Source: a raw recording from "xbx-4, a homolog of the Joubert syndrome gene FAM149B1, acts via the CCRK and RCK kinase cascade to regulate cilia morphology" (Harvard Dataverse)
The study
The authors filmed GFP-tagged XBX-4 in sensory cilia of live wild-type and dyf-18 mutant worms (DYF-18 is the CCRK kinase), in amphid, phasmid and AWA neurons, to make kymographs and measure particle velocities. All recordings were deposited, including those filed as not moving or discarded, so movement should not be assumed.

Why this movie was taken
It is one of several recordings of amphid cilia, in the head, in the dyf-18 mutant. Grey is GFP::XBX-4 from the xbx-4 promoter (promoter and tag order inferred from the file name); dendrites and tissue autofluorescence may also appear. Single plane, one channel (488 nm), full field 512 x 512 px, 0.133 µm per pixel; 304 frames, 0.301 s apart, 0 to 91.1 s. No stimulus is recorded; age, immobilisation and body orientation are unknown. Display: light smoothing, fixed contrast, gamma 0.5, no bleach correction; the brightest spots may clip. The stack was probably motion-aligned, so shifting black edges and whole-image jumps or rotations can be artefacts.

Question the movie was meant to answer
Where is GFP::XBX-4 in the amphid cilia of a dyf-18 mutant, and do any GFP particles move along them, in which direction and how fast?

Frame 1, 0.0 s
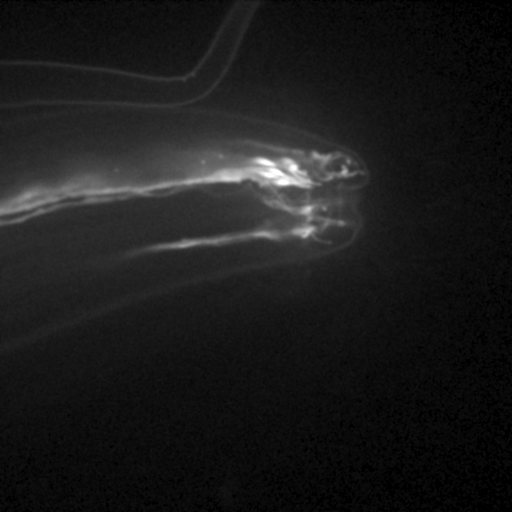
The amphid is the worm's main chemosensory organ. On each side of the head, twelve neurons send dendrites forward to the nose, most ending in cilia that are exposed through a pore or embedded in the sheath glia. In wild-type channel cilia, kinesin-II and OSM-3 carry intraflagellar transport (IFT) trains toward the tip and dynein returns them, typically at about 0.5 to 1.3 µm/s. DYF-18 acts with the MAK-type kinase DYF-5 to restrain cilium length and regulate these motors. The recording asks where XBX-4 sits without DYF-18, and whether it still travels like IFT cargo.

Here GFP::XBX-4 is abundant and has reached the nose. It fills two dendrite bundles, probably left and right or dorsal and ventral groups, and is most concentrated in elongated, overlapping endings roughly 7 to 15 µm behind the nose tip. These are probably swollen dendrite endings and proximal cilia, though crowding hides the ciliary bases. Thinner, crooked processes nearer the tip may be misshapen cilia or endings of other sensory neurons. Loss of DYF-18 therefore does not abolish dendritic XBX-4, but without a wild-type comparison I cannot call the concentration abnormal, and one frame cannot reveal transport.

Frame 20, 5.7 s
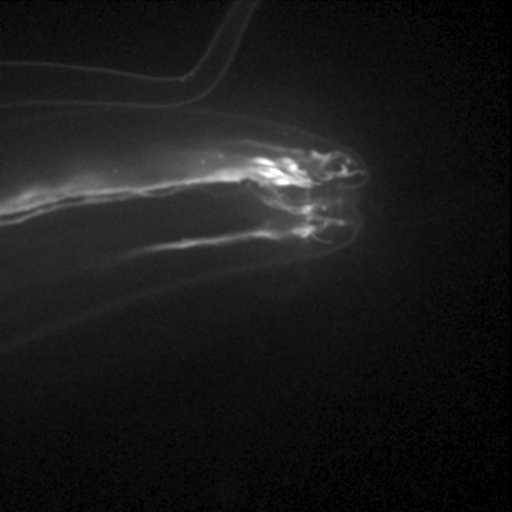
GFP::XBX-4 keeps the same distribution over these 5.7 s. The most concentrated pool stays in the overlapping endings behind the nose, the dendrite bundles remain filled, and the crooked anterior processes keep their shape. At typical wild-type IFT speeds, a train would cover about 3 to 7 µm in this time, much of a normal channel cilium. I can follow no discrete particle over such a distance in either direction, and the few small puncta beside the brighter dendrite bundle hold their positions, so they are not evidence of transport.

This steadiness could mean that most XBX-4 is retained at the endings, but a pool whose molecules exchange continually would look the same. Faint trains could also be hidden by the dense signal and crossing cilia, so the interval does not show that loss of DYF-18 stops XBX-4 transport. The unchanged contours suggest that the irregular endings are established structures rather than rapidly remodelling ones.

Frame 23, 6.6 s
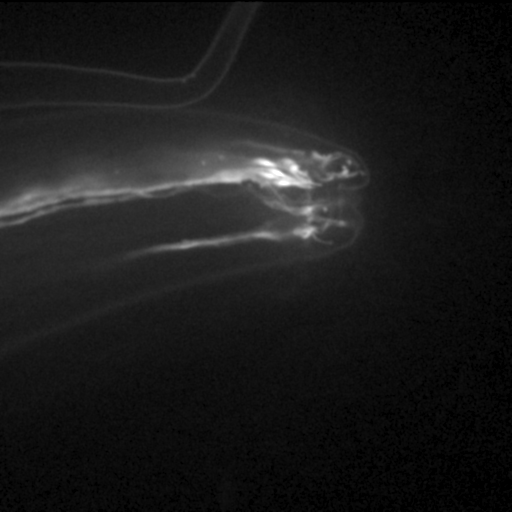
The amphid neurons hold GFP::XBX-4 in the same places over this 0.9 s. The dense pool stays in the overlapping endings behind the nose, with the dendrite bundles and crooked anterior processes unchanged. The small whole-field displacement carries the head along with everything else, so it is not movement of protein within cilia.

At wild-type IFT speeds a train would advance only about 0.5 to 1.2 µm in this time. That step should be detectable for an isolated particle, but easily lost among crowded, crossing endings. The two clearest puncta beside the brighter bundle keep their spacing from each other and from the dendrites. They are probably stationary vesicles or autofluorescent granules rather than IFT trains, since they lie off any resolvable cilium.

The interval is too short to strengthen the case for stalled transport. It fits a largely retained XBX-4 pool, and equally one whose faint traffic is masked.

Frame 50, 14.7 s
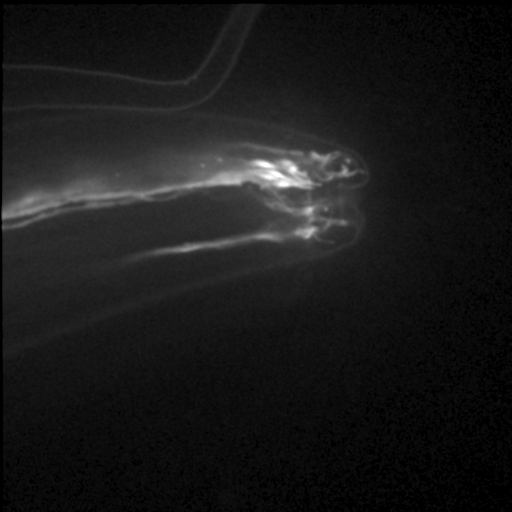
The dendrites and endings keep their GFP::XBX-4 in place for another 8.1 s, long enough for a train at wild-type IFT speeds to cover about 4 to 10 µm. I can follow no particle through the anterior processes, and no bright packet travels along either dendrite bundle toward or away from the endings. The crossings and uneven bright stretches in the dendrites persist, so they are probably fixed features of overlapping dendrites rather than moving cargo. The puncta beside the brighter bundle, including a fainter one farther from the nose, also stay put.

The main change is mechanical. From about 8 s the whole field, including a structure outside this head, turns by about 1°, and the dimmer group's endings slide forward by up to 0.5 µm before easing partly back. The hooked ending in the dimmer group becomes fainter while the thin process along the outer side of the dense endings stands out more. Such opposite changes during one displacement fit a small shift of focus without any change in XBX-4.

The repeated absence of visible traffic makes abundant bright trains less likely, but it still cannot exclude dim or crowded ones, or diffusion within the dendrites.

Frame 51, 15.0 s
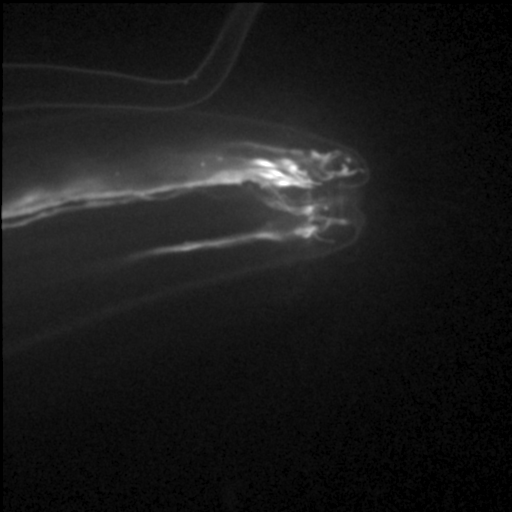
The amphid neurons show no redistribution of GFP::XBX-4 over this single 0.3 s step. The dense pool in the overlapping endings, the filled dendrites and the crooked anterior processes keep the same arrangement. The puncta beside the brighter bundle hold their spacing too, and a slight difference in their sharpness is within what focus and noise would give.

A train at wild-type IFT speeds would advance only about 0.15 to 0.4 µm here, roughly one to three camera pixels. The whole head, including its cuticle outline, shifts by a similar amount, so only movement relative to neighbouring structures could count as transport, and I see none.

This step is too short to test whether XBX-4 moves without DYF-18. It adds only that the pool in the endings does not flicker or rearrange from one frame to the next, as expected of a retained pool or one in steady exchange.

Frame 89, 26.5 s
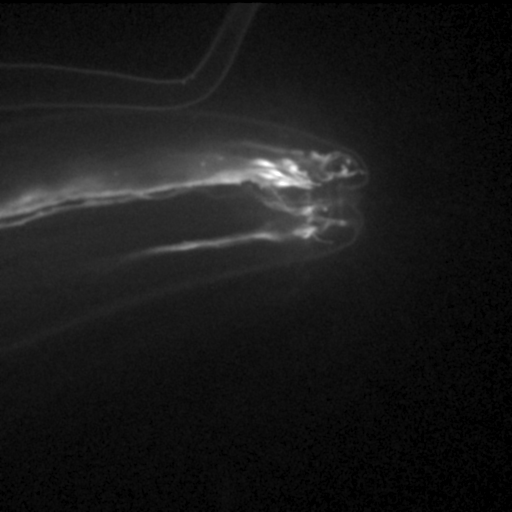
The amphid neurons still hold GFP::XBX-4 in the same compartments after another 11.5 s, with no net shift between dendrite, ending and anterior process. That is long enough for a train at wild-type IFT speeds to cover about 6 to 15 µm, comparable to or longer than a whole channel cilium. Dense endings, dendrites and anterior processes all dim by about 7 to 8% in this interval. Loss at the same rate in every compartment is what bleaching of GFP would give, whereas export from the endings would dim them and spare or brighten their neighbours. Delivery and removal of XBX-4 must therefore be nearly balanced or small relative to the pool, although clipping could hide modest changes in the brightest spots.

The split, crossing dendrites of the brighter bundle keep their arrangement, and the puncta beside it stay put relative to them, only softening slightly. Small contrast changes in the curled processes at the nose are probably focus, since their outlines persist. The whole head shifts slightly together, which is not transport.

This favours a stable or slowly exchanging XBX-4 distribution without DYF-18, but a steady stream of faint trains would leave the same overall pattern.

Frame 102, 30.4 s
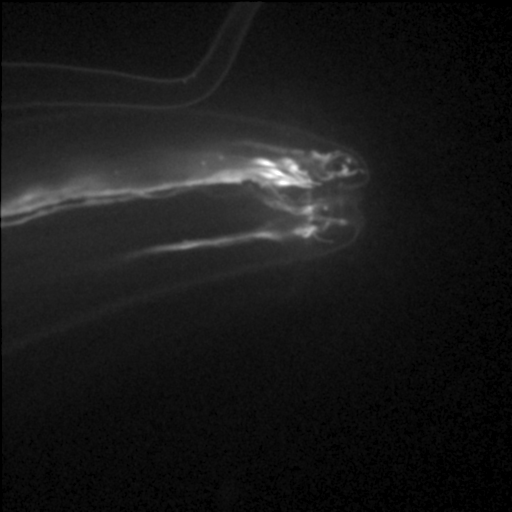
The amphid neurons keep GFP::XBX-4 in the same compartments for another 3.9 s, in which a train at wild-type IFT speeds would advance about 2 to 5 µm, a large part of the length of the crooked anterior processes. I can follow no packet leaving the dense endings toward the nose or returning to them, and the individual bright strands within the endings keep their shapes and relative positions. A small round spot among the dimmer group's anterior processes stays beside the same neighbours and does not brighten against them. It is probably a process seen end-on or a local swelling, rather than moving cargo.

The fixed strands suggest that much of the XBX-4 signal marks the shape of the endings themselves, as protein filling them or held there would. Exchange by diffusion or faint trains within those strands remains possible without DYF-18.

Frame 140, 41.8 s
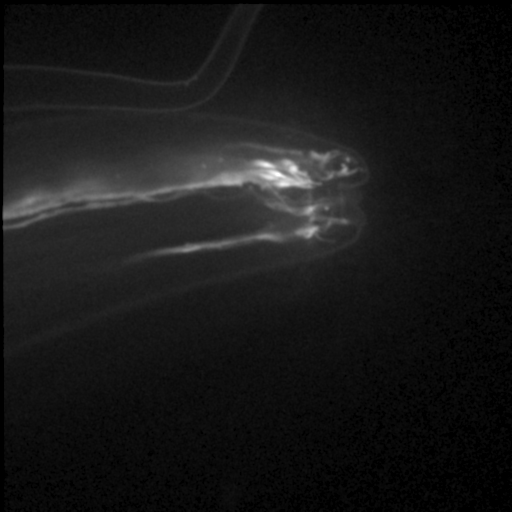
The amphid neurons keep their GFP::XBX-4 distribution through another 11.4 s, time for a train at wild-type IFT speeds to travel about 6 to 15 µm. The dense endings neither empty into the anterior processes nor gain visible signal from the dendrites. Endings and dendrites instead fade together by roughly 5 to 10%, as bleaching would do. The crossing strands of the brighter bundle keep their pattern, and the paired puncta beside it hold their spacing, so they still look like stationary vesicles or granules.

Nearer the nose, the round spot in the dimmer group stays among the same processes, which supports a fixed swelling or a process seen end-on. The hooked ending looks fainter, while the thin process along the outer side of the dense endings stands out more. From about 38 s the whole field, including a structure outside this head, has again turned by about 1°, and the dimmer group's endings have slid forward by roughly 0.3 µm. Altered focus during that displacement is more likely than XBX-4 leaving.

XBX-4 in this dyf-18 mutant therefore seems mostly resident or in balanced exchange. Dim trains crossing the dense endings could still be missed.

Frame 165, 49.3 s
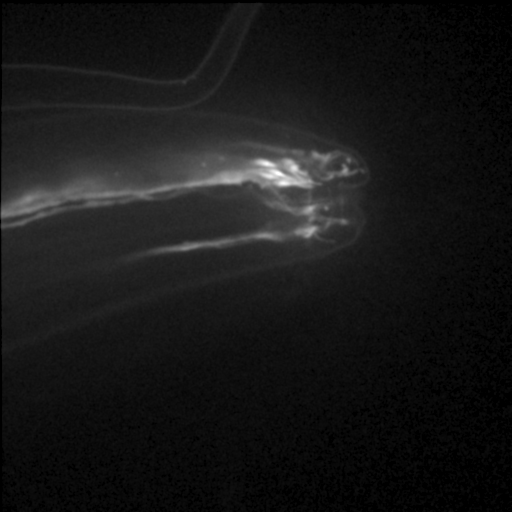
The amphid dendrites hold GFP::XBX-4 in a steady, continuous pattern for another 7.5 s, and the endings they supply neither gain nor lose visible protein. In other work on worm phasmid neurons, dynein carries vesicles coated with IFT proteins along dendrites at about 1.7 to 1.9 µm/s, while BBSomes reach the ciliary base by diffusion (PMC11970479). Such a vesicle would cover about 13 to 15 µm here. I can follow none. The swelling on the dimmer dendrite and the crossing strands of the brighter bundle keep their places relative to their neighbours, so they are structural rather than packets in transit.

This smooth filling probably reflects soluble or diffusely distributed XBX-4, which could reach the ciliary bases by diffusion without visible carriers. The dimmer dendrite's fade away from the nose probably marks where it leaves the focal plane, not the edge of its XBX-4 supply.

Near the nose, the hooked process and round spot persist, supporting focus as the cause of the earlier dimming. Faint ciliary trains remain untested.

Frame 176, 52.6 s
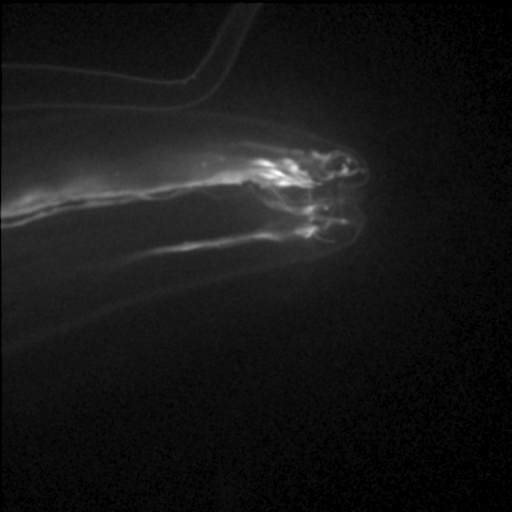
The amphid neurons keep their GFP::XBX-4 where it was for another 3.3 s, in which a train at wild-type IFT speeds would advance about 1.7 to 4.3 µm. The most informative places are the thin processes that curve from beneath the dense endings toward the dimmer group, because they are less crowded and a bright train should stand out there. They hold their course and uneven brightness, and I can follow no packet along them. Their identity is uncertain: they may be displaced cilia or fine dendritic endings, so the absence of traffic there need not apply to every amphid cilium.

The puncta beside the brighter bundle also stay in place, with no consistent change in their sharpness, while the thin process along the outer side of the endings softens slightly, probably from focus. This modestly strengthens the case against frequent, bright XBX-4 trains in this mutant, while leaving dim trains and diffusion open.

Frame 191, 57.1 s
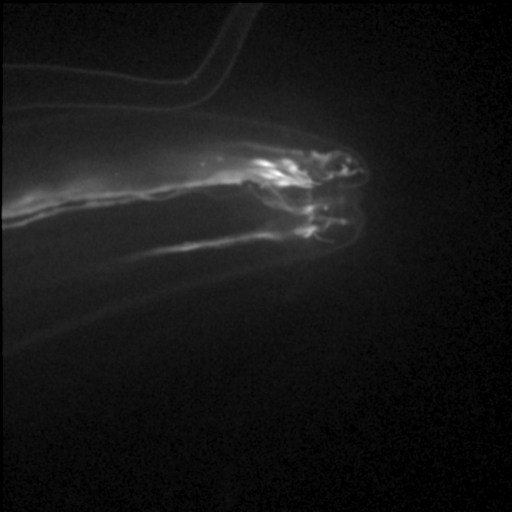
The amphid neurons keep GFP::XBX-4 in the same compartments for another 4.5 s, in which a train at wild-type IFT speeds would advance about 2 to 6 µm. The two dendrites that run side by side in the brighter bundle offer a useful test, because a dark gap separates them for part of their length. Each stays continuously filled, their crossing point stays put, and I can follow no packet along either one. The diffuse signal beside them also persists; it is probably out-of-focus dendrites or other tissue rather than a moving XBX-4 pool.

The paired puncta are slightly sharper in the same places, and the faint strand looping beneath the bundle is unchanged within noise. Neither offers a sign of XBX-4 moving. XBX-4 still looks resident or in balanced exchange without DYF-18, with dim ciliary trains unresolved.

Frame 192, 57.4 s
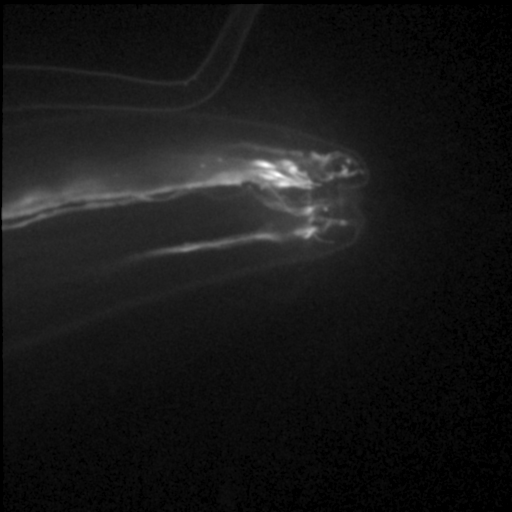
The amphid neurons keep GFP::XBX-4 in the same dendrites, dense endings and anterior processes over this single 0.3 s step. A train at wild-type IFT speeds would advance only about 0.15 to 0.4 µm, and the whole field shifts by about 0.13 µm, one camera pixel. The bright strands within the endings, the dendrite crossing and the thin processes curving toward the dimmer group all move together, as does a structure outside this head, so I see no transport relative to neighbouring structures.

The paired puncta beside the brighter bundle keep their spacing. They and the hooked process look slightly less crisp, but by no more than they usually vary from frame to frame, so this says nothing about XBX-4 leaving them. The step is too short to say whether dim XBX-4 trains run without DYF-18.

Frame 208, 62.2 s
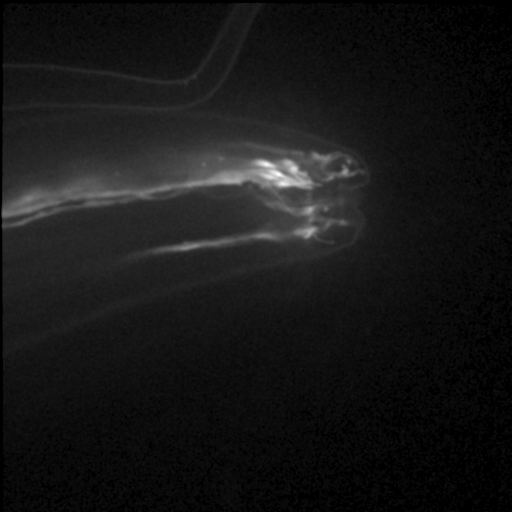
The amphid neurons keep GFP::XBX-4 in the same compartments for another 4.8 s, in which a train at wild-type IFT speeds would advance about 2.4 to 6 µm. A thin process that runs toward the nose along the outer side of the dense endings is relatively isolated, so a bright packet should show up there. It stays faintly and continuously filled, and I can follow nothing along it in either direction. It could be a cilium or a dendrite of another sensory neuron, so it tests XBX-4 traffic only in that process.

The swelling on the dimmer dendrite stays put, and the dense endings show no obvious gain or loss. The puncta beside the brighter bundle, including the faint one farther from the nose, hold their positions while their sharpness varies slightly, again fitting focus. XBX-4 without DYF-18 still looks resident or in balanced exchange, with dim trains unresolved.

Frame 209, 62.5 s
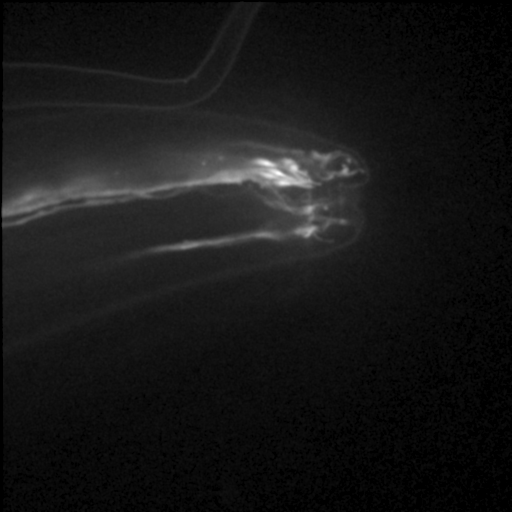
The amphid neurons show no redistribution of GFP::XBX-4 over this single 0.3 s step. The dense endings keep their individual bright strands, and the swelling on the dimmer dendrite and the crossing in the brighter bundle stay in register with their neighbours. The whole field shifts sideways by about 0.1 to 0.15 µm, roughly one camera pixel and at or below the distance a slow IFT train would travel. Dendrites, endings, puncta and a structure outside this head all shift together, across the dendrites rather than along them. Cargo moving on ciliary or dendritic microtubules would instead advance along its own process relative to its neighbours, and I see none doing so.

The paired puncta keep their spacing, and the slight differences in their sharpness are no larger than earlier frame-to-frame flicker. The step is too short to test for dim XBX-4 trains without DYF-18, so the reading of a resident or evenly exchanging pool stands unchanged.

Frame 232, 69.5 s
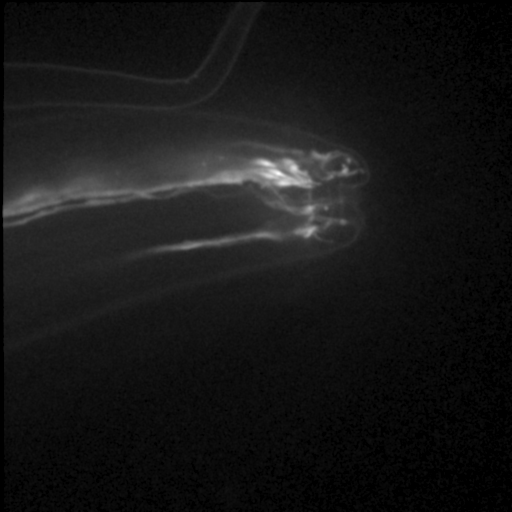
The amphid neurons keep GFP::XBX-4 in the same dendrites, dense endings and anterior processes for another 7 s, in which a train at wild-type IFT speeds would advance about 3.5 to 9 µm. The split dendrites, their crossing and the swelling on the dimmer dendrite stay in place relative to one another, and I can follow no packet passing between them and the endings.

Near the nose, one short process in the dimmer group looks a little more spot-like toward its anterior end, but the difference is within frame-to-frame scatter and the neighbouring hooked process is unchanged. XBX-4 gathering at a ciliary tip could produce such a spot, but I see no particle arriving there. The paired puncta beside the brighter bundle clearly soften without moving, so a slight focus shift is more likely. The distribution still fits resident or evenly exchanging XBX-4 without DYF-18, and dim or crowded ciliary trains remain possible.

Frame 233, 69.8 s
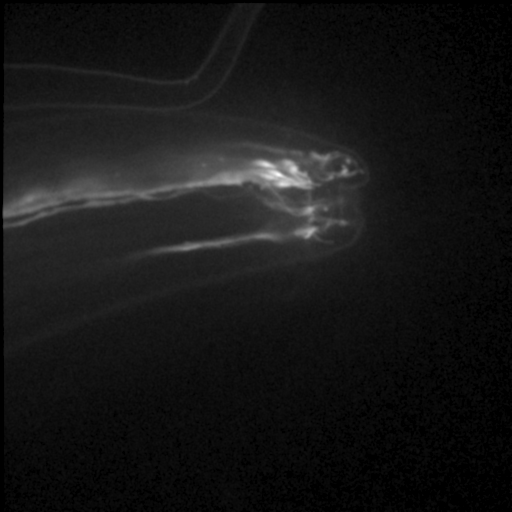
The amphid neurons show no redistribution of GFP::XBX-4 over this single 0.3 s step. The strands within the dense endings, the dendrite crossing in the brighter bundle and the swelling on the dimmer dendrite stay in register while the whole field shifts by about 0.1 to 0.15 µm, roughly one camera pixel. A slow IFT train would advance a similar distance, but along its own process, and I see no signal doing so.

Near the nose, the short process in the dimmer group that had looked spot-like at its anterior end now reads more as a continuous streak. A change this quick, with no particle leaving, weakens the idea of XBX-4 gathering at a ciliary tip and better fits noise, slight focus or motion blur. The puncta beside the brighter bundle keep their spacing. Whether dim XBX-4 trains run without DYF-18 remains untested by so short a step.

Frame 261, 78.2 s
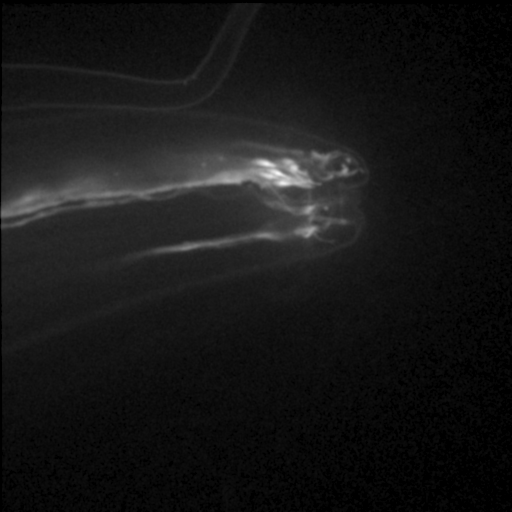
The amphid neurons keep GFP::XBX-4 in the same dendrites, dense endings and anterior processes for another 8.4 s, in which a train at wild-type IFT speeds would advance about 4 to 11 µm. Along the dendrites, the paired strands, their crossing and the swelling on the dimmer dendrite hold their places relative to one another, and I can follow no packet toward or away from the nose. The dimmer dendrite's faint posterior end does not advance either, which fits a dendrite leaving the focal plane better than a front of XBX-4 filling it.

Near the nose, the round spot in the dimmer group and the faint link between the two groups stay beside the same neighbours and vary in contrast only about as much as between successive frames. No particle passes between them. XBX-4 without DYF-18 still looks resident or in balanced exchange, but diffusion and dim ciliary trains remain possible.

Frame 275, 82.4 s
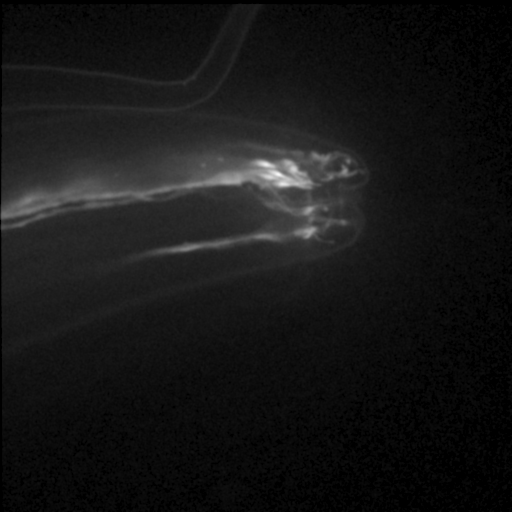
The amphid neurons keep GFP::XBX-4 in the same compartments for another 4.2 s, in which a train at wild-type IFT speeds would advance about 2 to 5.5 µm. The dimmer dendrite stays uneven, with a bright middle stretch, a swelling and a fainter neck before its ending. All three hold their places, and I can follow no packet crossing the neck. If XBX-4 is soluble, diffusion should even out its concentration over a few micrometres within seconds, so the lasting unevenness probably reflects dendrite thickness, overlap, focus or local binding rather than cargo in transit.

Near the nose, the round spot in the dimmer group stays in the same place and looks a little less sharp. I cannot tell whether it belongs to a neighbouring curved process, but a spot that never travels is unlikely to be a train. The paired puncta stay put with no clear change in sharpness. Dim or crowded ciliary trains without DYF-18 remain unresolved.

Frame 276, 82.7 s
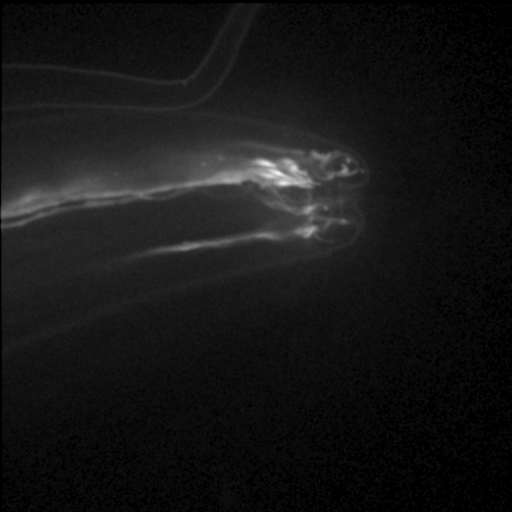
The amphid neurons show no redistribution of GFP::XBX-4 over this single 0.3 s step. The dense endings keep their separate bright strands, and the dimmer dendrite keeps its bright middle stretch, swelling and fainter neck, with no packet entering or crossing that neck. The whole field shifts by roughly 0.1 to 0.15 µm, mostly across the dendrites and carrying both groups and a structure outside this head together. A slow IFT train would advance a similar distance, but along its own process and relative to its neighbours.

The paired puncta keep their spacing and show no consistent change in sharpness. Near the nose, the round spot stays beside the same processes and looks separate from the curved one, so this frame gives no support for their being continuous. The step is too short to test for dim XBX-4 trains without DYF-18, and a resident or evenly exchanging pool still fits.

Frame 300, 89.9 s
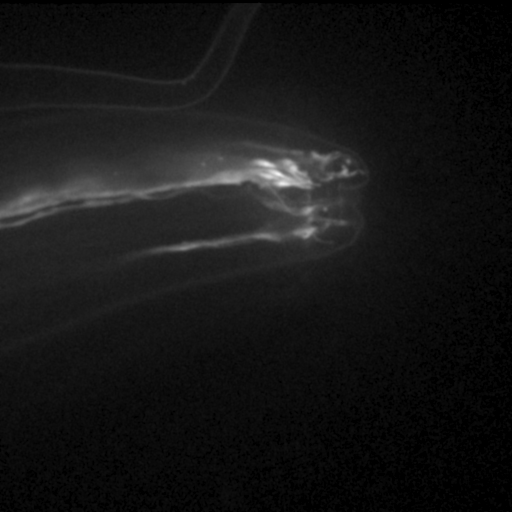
The amphid neurons keep GFP::XBX-4 in the same dendrites, dense endings and anterior processes for another 7.2 s, in which a train at wild-type IFT speeds would advance about 3.6 to 9.4 µm. I can follow no particle toward or away from the nose. In the dimmer group, the round spot stays beside the same neighbours, which fits a fixed swelling or a process seen end-on. The hooked process and the adjoining short streak vary in sharpness without any packet entering or leaving, so focus remains the likelier cause.

Near the end of the recording, signal in dense endings, dendrites and anterior processes has fallen to about 63 to 65% of its starting level, at nearly the same rate in each. That fits bleaching, with no sign that the endings have emptied into their neighbours or spread forward. Without DYF-18, XBX-4 still occupies the dendrites and their endings, probably as a resident pool or one in balanced exchange. I have no particle from which to read a direction or speed. Excluding dim or crowded trains would need sparser labelling of identified cilia, and blaming the missing DYF-18 would need a wild-type comparison.

